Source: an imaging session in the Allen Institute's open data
# A motor cortex neuron earns water with ordinary bursts in different company

For 21 minutes, a mouse's water depended on one neuron in its motor cortex. One might expect that neuron to become the most changed cell in its neighbourhood. Averaged over the task, it was active about as much as at rest, while the typical cell recorded beside it, starting from a much lower level, more than doubled its active time.

What changed was its company. At rest it had a close partner, a second cell that joined most of its bursts. During the task the partner grew quiet and other cells fired alongside it, and afterwards the partner came back. For a few minutes in mid-session the rewarded neuron burst twice as often as at the start, its neighbours stirred less before each reward, and water came fast. Then the advantage faded. Around this one cell, the rest of the circuit was occupied with other things: licking, drinking, and the moments just after.

## The circuit and the task

The cells are excitatory neurons 125 micrometres below the surface of primary motor cortex, at the top of layer 2/3. Neurons in this layer combine input from sensory cortex, thalamus and one another, and drive the deeper cells that send commands out of the cortex. Here they made the calcium indicator GCaMP6s, which brightens when a cell fires. Twenty-five cells chosen by the experimenter were followed about 19 times a second in a female mouse nearly six months old. She sat head-fixed in a tube, so there was no running to measure.

One cell, the conditioned neuron, controlled a motorised water spout. After a tone, its brightness above a fixed threshold stepped the spout toward the mouth. Nine steps within ten seconds brought the spout into reach, and a lick released water. The next trial waited until the neuron was quiet. There were 100 trials, of which 79 were rewarded. The same cells were watched at rest for four minutes beforehand and for two periods of about five and a half minutes afterwards. The link between cell and spout was tight: the neuron's trace and the stepping rule together reproduce the outcome of all 100 trials.

Signal sizes below are percentages above a cell's own baseline brightness. A cell counts as active when it exceeds twice its baseline, and a burst is a distinct peak above that level.

In a larger study of this task, conditioned neurons increased their activity within tens of trials, and did so more than most surrounding cells (Daie and colleagues, bioRxiv preprint, 2026). The measurements that follow come from this one session, and the mechanisms offered for them are interpretations.

## The task recruited many quiet neighbours

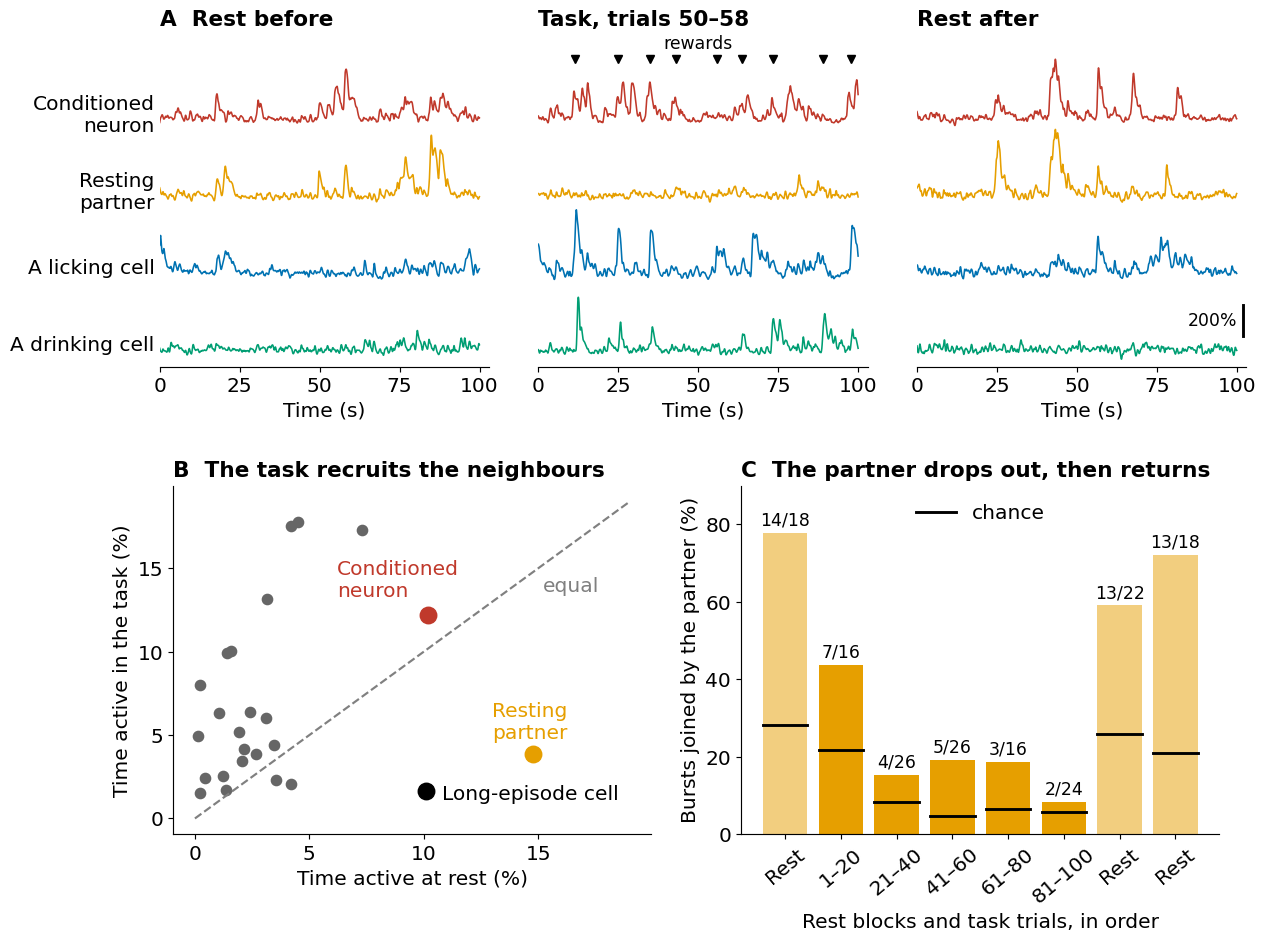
The conditioned neuron was active 10% of the time across the three rest periods and 12% during the task, a difference within its ordinary fluctuation (panel B). The median neighbour was active 2.5 times as much in the task as at rest. Fifteen of the 24 neighbours increased reliably, and 12 still did once the signal common to all cells was discounted. Some were almost silent without the task. One went from 0.2% of the time to 8%.

Starting level explains much of this contrast. Experimenters in this task choose a cell that is already active, because a silent one never moves the spout. The median neighbour was active only about 2% of the time at rest and gained about two percentage points, much as the conditioned neuron did. Seven neighbours, however, gained 8 to 13 points. This probably reflects what the task adds to the animal's life: a moving object, licking and water. Many of the recruited cells fired around those events. Being engaged by the task and being the cause of reward were thus separate properties here.

## A resting partner dropped out and then returned

Before the task, one cell stood out as the conditioned neuron's partner. Their signals had a correlation of 0.69, twice that of the next best cell, and the partner joined 14 of the conditioned neuron's 18 bursts.

The partnership loosened within minutes (panels A and C above). The partner joined 7 of 16 bursts in the first 20 trials and only 14 of 92 thereafter. Its active time fell from 15% at rest to 4% in the task, and the correlation fell to 0.31. The two cells never became wholly independent, since joint bursts remained about twice as common as chance. Mostly, the partner fired less while the conditioned neuron carried on.

When the task ended, the pair re-formed. The partner joined 13 of 22 bursts in the rest period that began half a minute later, and 13 of 18 in the final one, with correlations of 0.44 and 0.62. This recovery rules out a cell that had simply faded or drifted out of focus. The other cells, meanwhile, kept much of their arrangement: across all 300 pairs, the pattern of who fired with whom was similar in task and rest (correlations of 0.56 to 0.64).

So quick a reversal suggests a change of input more than a lasting change in the connection between two cells. My guess is that both are driven by something the mouse does when idle, perhaps a particular fidget or posture, and that during the task the conditioned neuron is reached by another route that spares the partner. Task-related inhibition of the partner would look the same. Its quietness was not enough for good performance, because it stayed quiet when performance later declined.

## Speed came from more frequent bursts, and it did not last

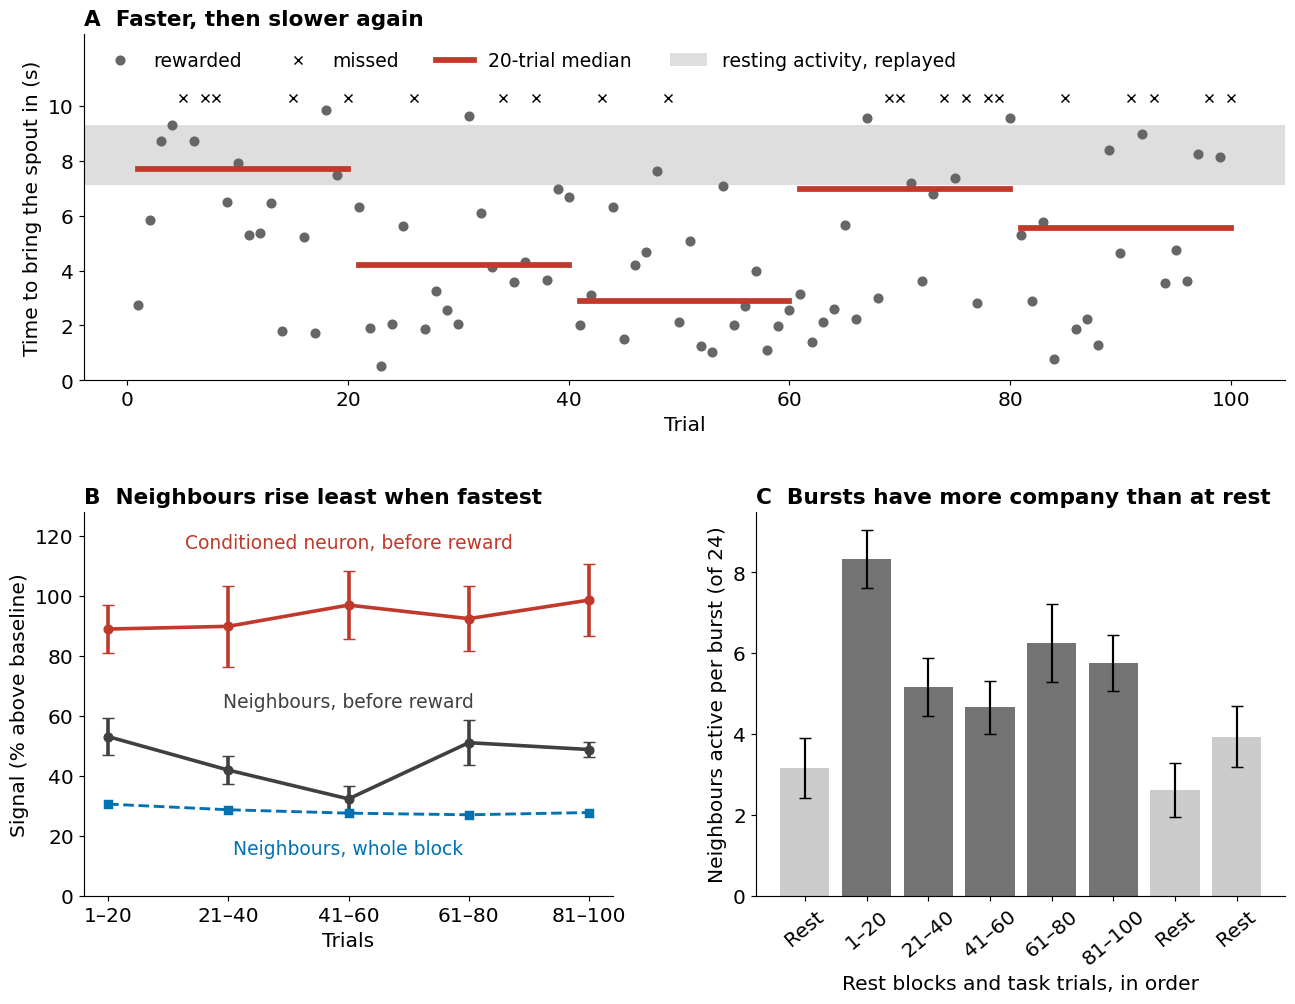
A 79% success rate overstates the skill involved. Had the neuron simply behaved as it did at rest, at the same baseline brightness, the rules would have paid out on 55 to 67% of trials. The median trial would have lasted 7.1 to 9.3 seconds, counting misses as ten (grey band, panel A).

The first 20 trials were no faster than that, with a median of 7.7 seconds. The next two blocks of 20 took 4.2 and 2.9 seconds, and trials 50 to 68 were all rewarded. The last two blocks slowed again, to 7.0 and 5.5 seconds. The best 20-trial stretch was faster than luck readily explains: shuffled trial orders matched its mean time only 0.5% of the time, and its median 5% of the time.

The neuron's bursts did not grow. Their median height was 208% in the first block and 200% in the fastest. Their rate doubled, from 3.4 to 6.9 a minute, and then dropped to 3.8 and 5.4 in the last two blocks. The doubling began from a low point, since the rate at rest beforehand was 4.5. A single burst was enough to win. Bursts began during the response period on 52 trials, and all 52 were rewarded, typically 1.1 seconds later. The remaining rewards came from smaller fluctuations that inched the spout along. Timing stayed loose, however, and 55 of the neuron's 108 bursts began when the spout was not under its control.

The mouse may therefore have learned to call up more often an event that the circuit could already produce. The later decline looks partly motivational. Unrewarded bouts of licking fell from about 20 per block to 5 and 7 in the last two, as expected of an animal growing less thirsty. The neuron's baseline also dimmed by about 5% against a fixed threshold, but restoring that brightness would have recovered only about 0.6 seconds and at most two missed trials. A passing peak in engagement could explain the whole arc, and one session cannot separate that from learning.

## The neighbours joined in least when control was best

The conditioned neuron had more company in the task than at rest. On average 5.8 neighbours were active within a second of each of its bursts, against 3.2 at rest (panel C above). The extra company came around rewards, and bursts at other times had only 3.0. Within the task, the number fell from 8.3 in the first block to 4.7 in the fastest.

If fast trials came from exciting the whole area, the neighbours should have been most active just before those rewards. Instead they rose least then (panel B above). In the 1.2 seconds before reward, their mean signal was 53% in the first block and 32% in the fastest, with 20 of the 24 cells lower. It returned to about 50% when performance slipped. This was no general quietening, because their average over each whole block stayed at 27 to 31%. The conditioned neuron held at 90 to 98% before reward, although the reward rule itself tends to fix that value.

The same contrast appeared at the very start of its bursts. Early in the session, a burst during a trial came with a 33% rise in the neighbours. In the fastest block it came with a 6% rise, although the conditioned neuron rose about as much. That comparison rests on only nine and ten bursts. Across single trials, slower successes also went with more active neighbours (rank correlation 0.35), though this became marginal once their level two to three seconds earlier was subtracted.

This resembles the sparse changes reported by Daie and colleagues, and suggests that selectivity can come and go within a session. A plausible account is that the mouse first reaches the cell through broad efforts that stir much of motor cortex, finds a narrower action that works, and later loses it. A plainer alternative is that slow trials leave more time for fidgeting and anticipatory mouth movements. Either way, a uniform rise in excitation does not describe the best minutes.

## Each reward unfolded as a sequence through different cells

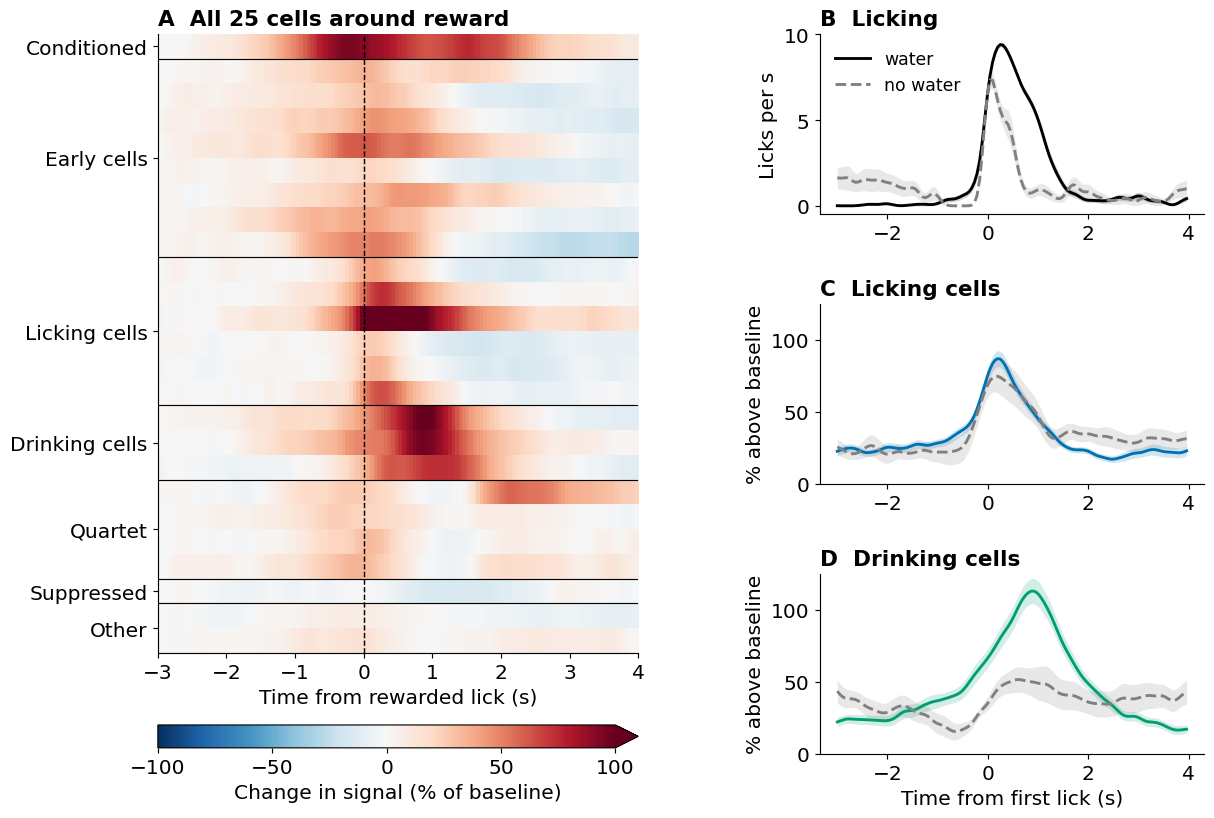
Twenty-two of the 25 cells were clearly modulated around reward, compared with the same traces shifted in time. On average they fell roughly into successive groups (panel A).

The conditioned neuron reached half its peak about one second before the rewarded lick. Eight early cells, including its weakened resting partner, rose at about the same time, 0.6 to 1.4 seconds before the lick. Six licking cells rose sharply about 0.2 seconds before the tongue touched the spout and peaked 0.1 to 0.25 seconds after. Three drinking cells peaked at 0.8 to 1.0 seconds, near the end of a bout that typically held ten licks and lasted 1.1 seconds. Licking cells peaked before drinking cells in both odd and even trials.

Bursts between trials show which parts of the sequence belong to the burst and which to its consequences. When the conditioned neuron fired with no effect on the spout, the early cells still rose about half as much as during trials, 15% against 31%. One to two and a half seconds on, the licking cells had risen by only 4% against 34%, and the drinking cells by 10% against 43%. The early cells therefore probably share some input with the conditioned neuron. The later groups seem to need the spout to arrive and the mouse to act, and are not a chain that the burst sets off automatically.

Licks that released no water partly separate the two later groups (panels B to D). In 24 such bouts of at least three licks, the licking cells rose about four-fifths as much as they did for water, and the three strongest about three-fifths. The drinking cells rose about half as much, 31% against 67%. Dry bouts were also shorter, so the drinking cells could reflect water, swallowing or sustained licking.

Tongue and jaw regions of mouse motor cortex are known to encode the direction of licking and to be needed for licks to the opposite side (Mayrhofer and colleagues, Neuron, 2019). The licking cells here probably receive such a motor signal, since they led contact and did not need water to respond. Three of them, and several early cells, rose little or no more than the 30% common to all cells, and could be reporting surrounding fibres.

## Four cells formed a tight ensemble with its own schedule

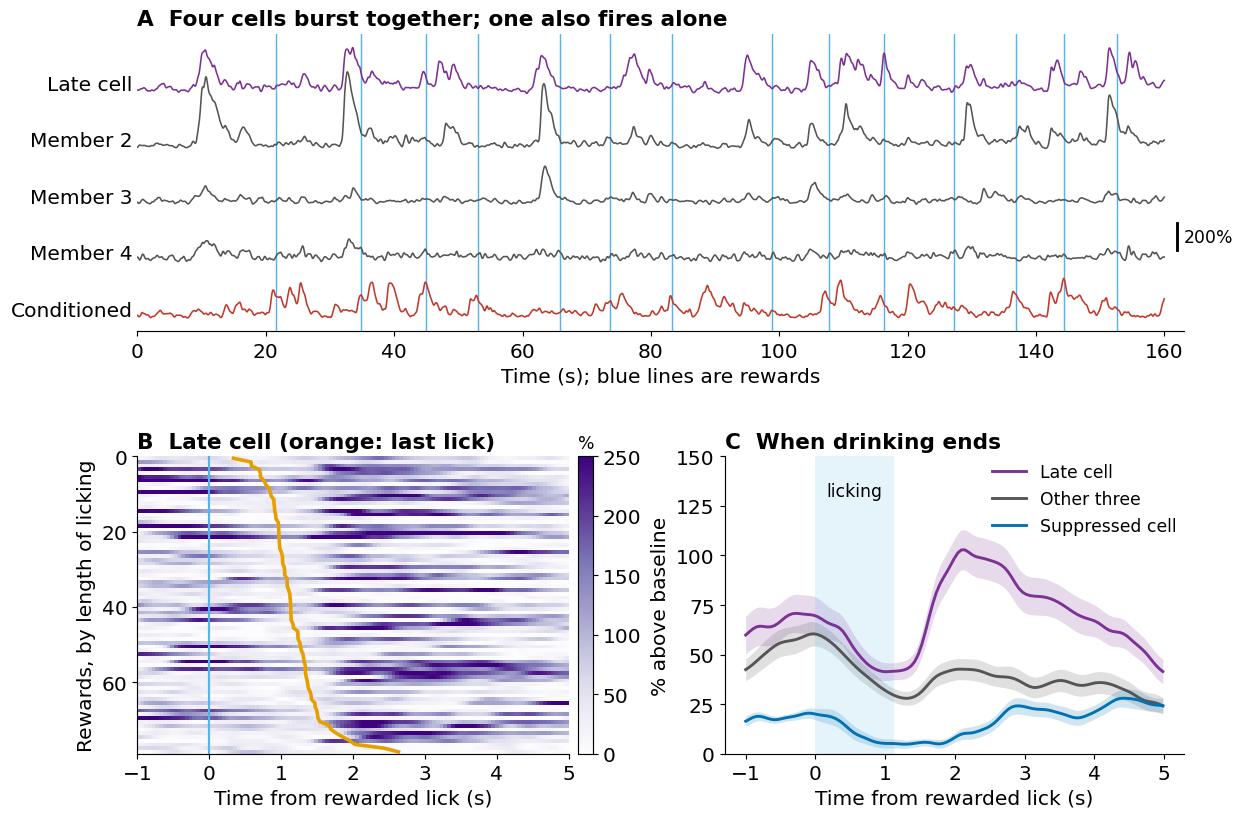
A strongly coordinated group in the field had little to do with the conditioned neuron. This quartet burst abruptly 68 times during the task, with a median gap of 18 seconds (panel A). Two members took part in nearly every burst, and all four passed the burst threshold in about a third. Their pairwise correlations were 0.56 to 0.73, against 0.18 for a typical pair and 0.09 to 0.17 with the conditioned neuron. Their coupling survived removal of the signal common to all cells. Their frame-to-frame noise was independent, so they were not one patch of tissue counted four times, although some could be parts of the same neuron.

The quartet was already coupled at rest before the task (0.48 to 0.77), although it burst less often then. During the task it fired in rewarded trials, in missed trials and between trials. It did avoid one moment. None of its bursts began in the first second of drinking, where about four would be expected by chance, and 14 began in the next second.

The four cells probably share a strong input, perhaps reinforced by connections among themselves. An intermittent movement that is incompatible with drinking, such as a shift of the forelimbs, would fit. That is a guess, as body movements were not measured here.

## One cell marked the aftermath of drinking

One member of the quartet had a second role. It sank during licking and then switched on sharply about 1.7 seconds after the rewarded lick, roughly half a second after the tongue's last contact (panels B and C above). A rise of more than 50% followed 37 of the 79 rewards. On 16 of those occasions none of the other three members rose comparably, so belonging to the ensemble did not dictate all of this cell's firing.

Surprisingly, its timing followed the start of drinking more closely than the last contact with the spout. A bout one second longer delayed it by only about 0.2 seconds. It showed no such response after dry licking, and rose similarly after just 1 of the 21 missed trials. It may accompany a stereotyped act that follows a fixed drop of water, such as a final swallow or a return to resting posture. Release from inhibition is another candidate. A different cell fell from 19% to 6% during drinking and recovered about two and a half seconds after the reward, though a dip that small could come from the surrounding tissue.

Two further cells, outside all these groups, showed little relation to reward. One of them was far from silent. In each of the three rest periods it produced a single episode of activity lasting 31 to 48 seconds, during which the conditioned neuron was quieter than usual. In the task its longest episode was 14 seconds, and its active time fell from 10% to under 2%. It may mark a slow behavioural state that working for water suppresses.

## How far this goes

These are 25 hand-picked cells, so the fractions are no census of the layer. Each signal includes some light from nearby fibres, which makes differences between cells more trustworthy than what they share. All shared a ripple of unknown origin, about 10% of baseline every second and a half. Brain motion was about a micrometre and accounted for 1 to 13% of any cell's variance, although it was sampled too slowly to exclude brief jolts. Times relative to behaviour could be offset by up to 0.3 seconds, which would not alter the order of the cells.

The protocol also commanded about two seconds of blue light after every trial, and the records do not say where it was aimed. No cell was detectably excited by it after missed trials, and the cell that followed drinking began half a second before it. A slower influence on performance cannot be excluded. The two later rests may have included light flashes, and were separated by a further period of apparent light delivery.

Within those limits, the session shows a neuron being put to use without being greatly changed. Its bursts grew no larger, their rate rose and fell with success, and the cells that fired alongside it depended on what the mouse was doing. Once the spout stopped mattering, it was firing with its old partner again.

